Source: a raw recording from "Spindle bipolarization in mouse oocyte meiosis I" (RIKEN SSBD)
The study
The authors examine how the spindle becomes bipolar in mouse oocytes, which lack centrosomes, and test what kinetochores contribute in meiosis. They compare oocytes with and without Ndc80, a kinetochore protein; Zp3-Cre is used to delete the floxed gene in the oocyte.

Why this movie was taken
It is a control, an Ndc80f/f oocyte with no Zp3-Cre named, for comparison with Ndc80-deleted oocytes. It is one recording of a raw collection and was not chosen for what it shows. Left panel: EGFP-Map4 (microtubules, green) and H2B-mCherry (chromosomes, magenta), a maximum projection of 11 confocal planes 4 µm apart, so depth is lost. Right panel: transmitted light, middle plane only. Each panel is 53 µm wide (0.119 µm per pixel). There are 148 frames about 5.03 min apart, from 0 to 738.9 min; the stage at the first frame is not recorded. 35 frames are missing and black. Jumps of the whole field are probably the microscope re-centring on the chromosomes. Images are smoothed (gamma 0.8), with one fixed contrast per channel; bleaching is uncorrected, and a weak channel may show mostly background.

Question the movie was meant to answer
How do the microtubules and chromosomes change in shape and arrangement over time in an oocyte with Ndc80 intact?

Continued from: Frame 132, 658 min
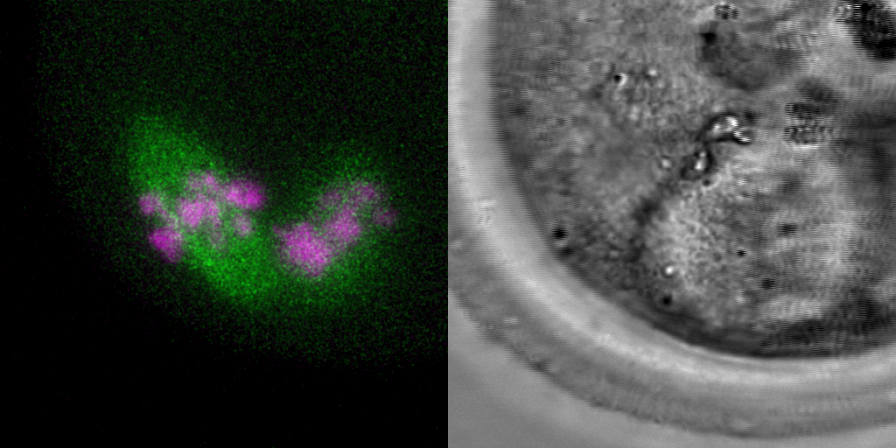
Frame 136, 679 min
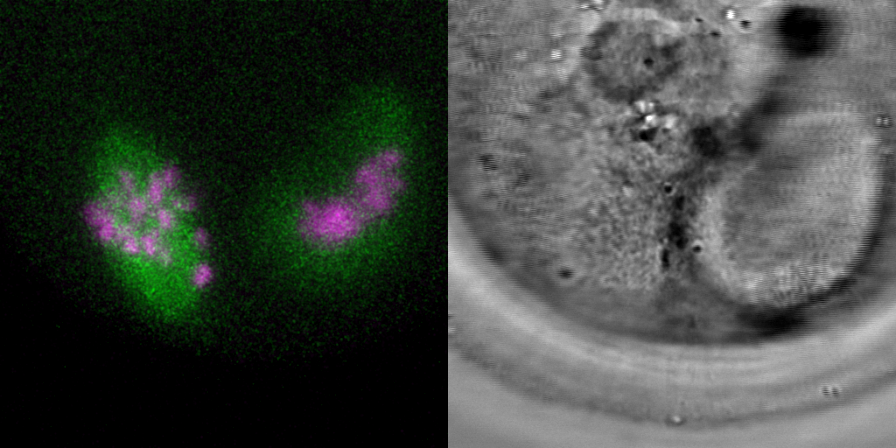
The oocyte keeps its bipolar prometaphase II spindle, but its dyads are not settled into a stable plate. Its H2B-mCherry bodies drew into a tighter belt at 664 min and had loosened slightly by 669 min. By 679 min about 14 separate bodies spread over much of the spindle, with one on the flank of the outer half. EGFP-Map4 stays about 24–26 µm long, so the spindle has not collapsed. A belt seen obliquely could explain much of the spread; real movements during attachment correction probably add to it. No two sister sets have parted.

Between 669 and 679 min the two chromosome sets move from about 16 to 24 µm apart while the polar body gains a clear outline, so the cells probably rolled again. The overlap has now gone, exposing the spindle's outer end as a rounded, broad pole near the cortex, and confirming that the other set belongs to the polar body. That set remains clumped in diffuse EGFP-Map4 extending on two sides. No microtubule bridge crosses the gap, though this does not prove abscission.

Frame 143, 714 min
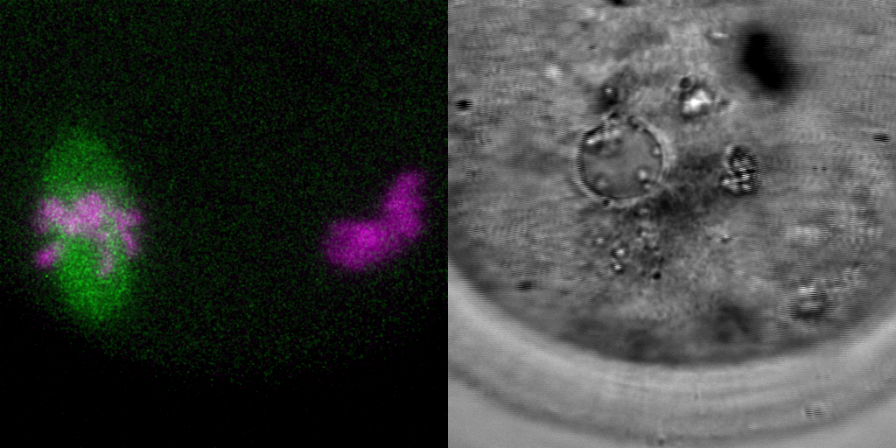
The polar body has abruptly lost its integrity, while the oocyte tightens its meiosis II chromosome belt. At 679 min its EGFP-Map4 was concentrated in an elongated body along the chromosomes, about 23 by 14 µm. At 684 min a similar total signal fills a taut sphere about 22 µm across almost evenly. The cell has rounded, and any microtubules around its chromosomes have probably fallen apart. By 689 min its outline and EGFP-Map4 have gone, the signal dropping to that of the oocyte cytoplasm, but its H2B-mCherry clump remains in view and stays condensed. The polar body probably lysed, releasing soluble protein while histones stayed on DNA. Alternatively it fused back with the oocyte through an uncut bridge: the focal plane where it lay now shows oocyte-like cytoplasm without debris. I see no microtubules forming around its chromosomes through 714 min. A focal shift alone would not remove EGFP-Map4 from the projection.

The oocyte's spindle stays about 24 µm long and bipolar as its axis turns. By 714 min most dyads form a denser belt, but a few still lie several micrometres toward the outer pole. Alignment is still incomplete, with no sister separation.

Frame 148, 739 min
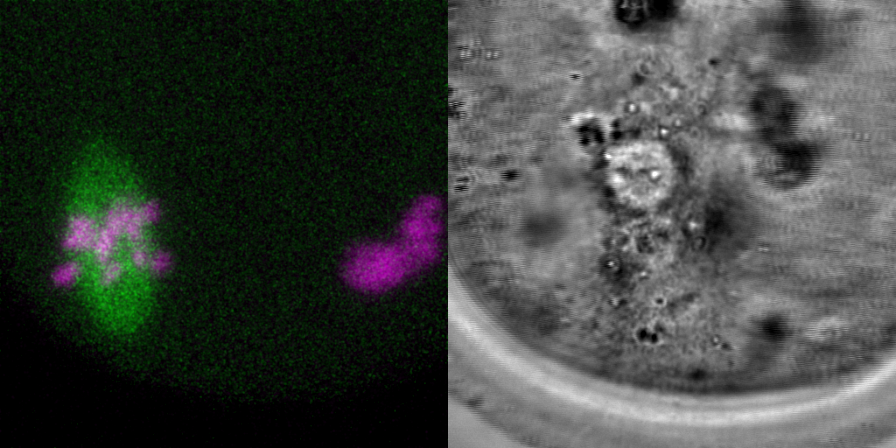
The oocyte ends the recording with a bipolar meiosis II spindle but no settled chromosome plate, so it is still in late prometaphase II. EGFP-Map4 stays about 24 µm long, with a tapered inner half and a blunter cortical pole. The H2B-mCherry dyads open into a looser, ring-like group by 719 min and stay uneven afterwards, so the tightening at 714 min did not last. Tilt may contribute, but one dyad remains at the flank toward the cortical pole whenever it is in view, and a second body flanks the opposite side by 739 min. Their kinetochores probably still lack stable bipolar attachment. No sister sets have parted. As in meiosis I, bipolarity preceded alignment with Ndc80 intact.

The polar-body chromosomes keep their condensed, bent form, about 34 µm from the spindle. They still gather no visible EGFP-Map4. This favours lysis over fusion only weakly: M-phase oocyte cytoplasm might be expected to support microtubule growth around them, but in another oocyte of the study, with Ndc80 restored, a chromosome body stranded away from the spindle also shows no visible aster for more than two hours. The vacuole-like sphere's smaller appearance probably reflects a different focal plane.

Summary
A mouse oocyte has no centrioles, so chromatin and acentriolar organizing centres supply microtubules that motors and crosslinkers sort into two poles, while kinetochores attach bivalents. EGFP-Map4, at first excluded from the nucleus, formed a focus there by 15 min; the oocyte left prophase between 30 and 40 min, as its nucleolus disappeared and chromatin condensed. By 96 min its bivalents ringed an apolar microtubule mass, which outgrew them by 196 min and, after looking round again near 231–251 min, became a bipolar barrel by 281 min. Alignment lagged: stray bivalents at 382–397 min closed up by 412 min, but bodies stayed at that flank to about 478 min. The spindle tapered and approached the cortex, probably on actin, mostly before 452 min. Homologs separated between 503 and 508 min, and a polar body formed by 513 min; its bridge narrowed to about 3 µm, but abscission was never shown. Without decondensing, the retained chromosomes dispersed as probable dyads (588–598 min), and the retained half-spindle gave way to a second array, convincingly bipolar by 658 min. The polar body lost its integrity between 684 and 689 min. The oocyte ended in late prometaphase II.

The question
The movie answers this clearly for the overall sequence, but only partly for fine organization. With Ndc80 intact, microtubules pass from an apolar ball (96–196 min) to a broad barrel (281–302 min) and a tapered spindle (397–493 min). Chromosomes go from ring to loose belt to uneven plate, then separate without visible laggards (508–513 min). Bipolarity precedes tight alignment in both divisions (281–397 and 658–739 min). Projection confuses tilt with scatter, as in the 493 min ring, where the foreshortened spindle favours tilt, and single kinetochore fibres are not resolved. This is one oocyte; it cannot show what Ndc80 contributes without the deleted oocytes.

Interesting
First, the polar body's EGFP-Map4 went from an elongated body around the chromosomes (679 min) to an even sphere (684 min) to nothing (689 min), while its chromosomes stayed condensed and gathered no visible microtubules. I am confident of the loss and favour lysis over fusion, but only weakly. A membrane marker plus a cytoplasmic dye injected into the oocyte would separate them.

Second, the oocyte's half-spindle thinned at 538 min, fanned out from 548 min, then became the bipolar array. Old microtubules may seed the meiosis II spindle, or be replaced. The sequence is clear, but reuse is a guess. Photoactivating tubulin in the half-spindle at telophase would test it.

Third, dyads left the equator repeatedly, and some stayed at the flanks until the end, although one travelled from the inner pole to the belt between 643 and 653 min. Attachments may be unstable while the spindle holds its length. I am moderately sure, because rolling mimics scatter. Finely spaced three-dimensional kinetochore tracking, with cold-stable fibre staining and a Mad2 reporter, would distinguish these.

